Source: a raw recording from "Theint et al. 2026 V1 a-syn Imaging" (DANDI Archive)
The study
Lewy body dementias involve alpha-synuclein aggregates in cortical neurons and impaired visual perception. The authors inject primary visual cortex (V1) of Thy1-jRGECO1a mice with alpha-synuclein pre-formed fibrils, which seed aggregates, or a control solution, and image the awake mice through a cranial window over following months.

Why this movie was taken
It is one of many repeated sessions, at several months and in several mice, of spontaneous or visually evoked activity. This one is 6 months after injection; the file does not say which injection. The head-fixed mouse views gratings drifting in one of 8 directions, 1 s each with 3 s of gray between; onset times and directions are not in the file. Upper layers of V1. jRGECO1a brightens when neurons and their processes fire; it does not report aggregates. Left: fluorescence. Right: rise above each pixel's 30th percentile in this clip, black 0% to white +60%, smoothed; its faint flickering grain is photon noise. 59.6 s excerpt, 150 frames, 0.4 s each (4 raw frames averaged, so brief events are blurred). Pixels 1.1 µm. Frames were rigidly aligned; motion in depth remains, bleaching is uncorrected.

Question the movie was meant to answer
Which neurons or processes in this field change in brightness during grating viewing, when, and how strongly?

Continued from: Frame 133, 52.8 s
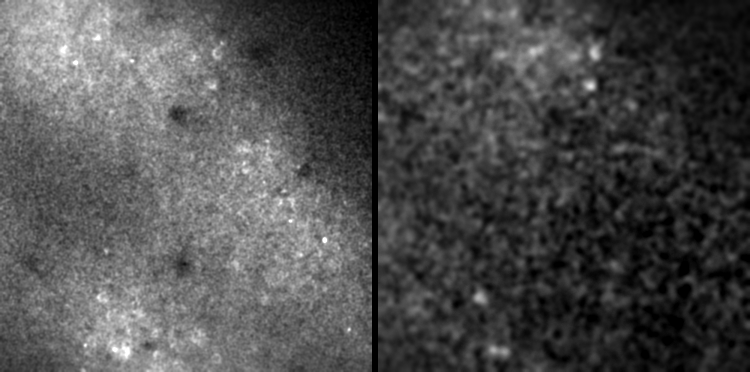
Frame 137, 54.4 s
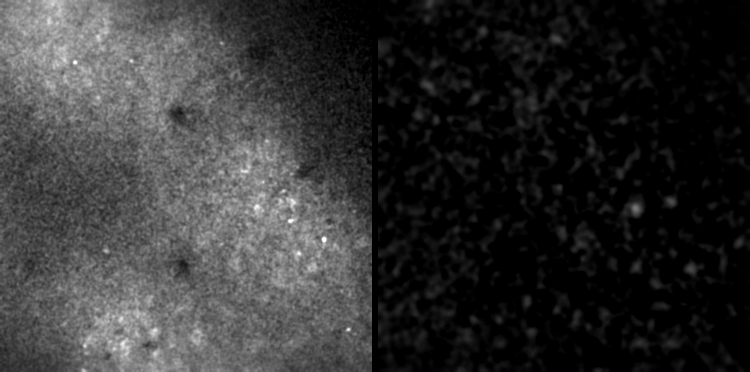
The shared activation that built up by 52.8 s now drains away over about 1.6 s, while single neurons still take brief turns. Neuropil weakens stepwise, from about 16% to 3% above baseline by 54.4 s, going dark in the right-hand tissue before the left. This is slower than the one-step ends of earlier cycles, although the indicator is just as fast, so shared input itself must fade more slowly here, perhaps because arousal persists beyond any grating response. Steady puncta and vessels remain in place.

Beside the upper vessel, the recurring soma largely loses its rise by 53.2 s. The cell below it stays strong, then is gone by 53.6 s, which fits the end of a burst. A right-edge soma, at most faint at 53.2 s, reaches the top of the scale at 53.6 s and is weak again at 54.0 s, probably a short burst outside the recurring set.

At 54.4 s two cells low in the ring-cell group are modestly raised, but nearby bodies sharpen too, so refocusing is possible.

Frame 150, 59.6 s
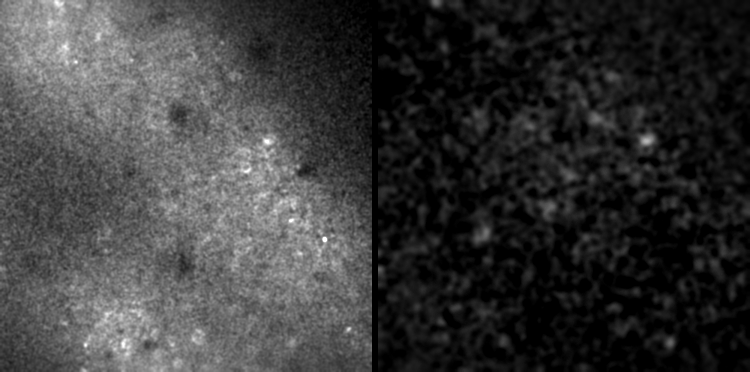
A soma in the upper left tissue, beside a steady punctum, fires at least twice near the end. Only faintly raised at 56.8 s, it brightens at 57.6 s, reaches the top of the scale at 58.0 s, is weaker at 58.4-58.8 s, peaks again at 59.2 s and is near baseline at 59.6 s. Its body stays visible throughout while the surrounding neuropil is low, so repeated bursts fit best. These fall outside the 4 s response window and are probably spontaneous.

The recurring set responds modestly once more: the upper-vessel and left-central somata rise at 56.0 s, and the lower-edge and lower-cluster somata at 56.4 s. A second mid-field cell stands out at 56.0 s and is gone by 56.8 s, as after a brief burst. A ring-group soma, weakly raised at 56.0 s, is strong at 59.6 s.

Neuropil is nearly silent at 54.8 s, jumps to about 12% above baseline at 55.6 s and stays near there until 56.8 s before falling at 57.2 s. The fall keeps the 4 s schedule even though the rise comes slightly early. The return of the same cells on the grating interval supports visual drive, without showing anything about aggregates.

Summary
Excitatory neurons in upper-layer V1 sit in a mesh of dendrites and axons. Spikes admit calcium, which brightens jRGECO1a; in Thy1-jRGECO1a lines it then halves in about 110-180 ms (PMC6181368), so a burst can vanish between 0.4 s frames. The main event is a response repeating every 4 s. A small set of somata brightens for about 1.2 s (at 0.0-0.8, 4.0-4.8, 8.0-8.8 s and so on to 56.0-56.8 s). The lower-cluster soma does so in all 15 cycles and the upper-vessel soma in nearly all, joined less regularly by a second upper-vessel cell, a left-central soma and the lower-edge soma. Neuropil averages 8-10% above baseline in these windows, dips just below baseline after them, and exceeds the rest of its cycle in 14 of 15. Other neurons fire off this schedule, alone (6.8-7.6 s, 58.0-59.2 s) or together: about seven at 34.4 s, three or four ring-group cells at 37.2 s, about fifteen at 49.2 s. Vessels and fine tissue texture stay stable across the recurring falls, so movement in depth does not explain them. A real depth shift is likely only around 43.2-44.8 s, when steady puncta fade, and perhaps briefly at 46.8 s.

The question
The movie largely answers it. The lower-cluster soma rises about 26-40% across its body (more at its centre, where the display saturates) in every cycle; the upper-vessel soma usually rises 30-95%, and the others roughly 10-75%. Their period equals the 1 s grating plus 3 s gray cycle and the response lasts about as long as a grating. Four other grating clips share the 4 s rhythm, while one spontaneous clip from another mouse lacks it. Visual drive is therefore the best explanation, although onsets are inferred from the period, and stimulus-evoked arousal or body movement, which can itself drive mouse V1 (PMC9905016), is not excluded. Direction tuning cannot be read, because directions are missing. The clip says nothing about fibril effects, since treatment is unknown.

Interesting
1. The lower-cluster soma responds in all 15 cycles, so if directions varied it is broadly tuned or driven by stimulus onset or luminance; the left-edge soma responds in only some cycles and may be direction-selective. Confidence in the locking is high, in the tuning low. Align the full recording to stimulus onset and direction, with running and pupil records and blank trials.

2. A site at the ring-cell group's edge rises at 0.0, 2.0-2.4, 9.2, 15.6, 18.0, 24.4, 37.2, 41.2, 49.2 and 59.6 s. It is probably one repeatedly active neuron outside the recurring set. Several rises (9.2, 37.2, 41.2, 49.2 s) come just as the driven window ends, hinting at an offset response; confidence is low. Test with longer recordings and varied grating durations.

3. Several bright puncta persist from 0.0 to 59.6 s, mostly without matching rises. Lysosomal indicator is the likeliest identity, since jRGECO1a puncta colocalize with LAMP-1 (PMC4846379); lipofuscin or filled processes remain possible. Compare emission spectra and indicator-free mice, then register the tissue to lysosomal and phospho-alpha-synuclein staining; nothing here identifies them as aggregates.

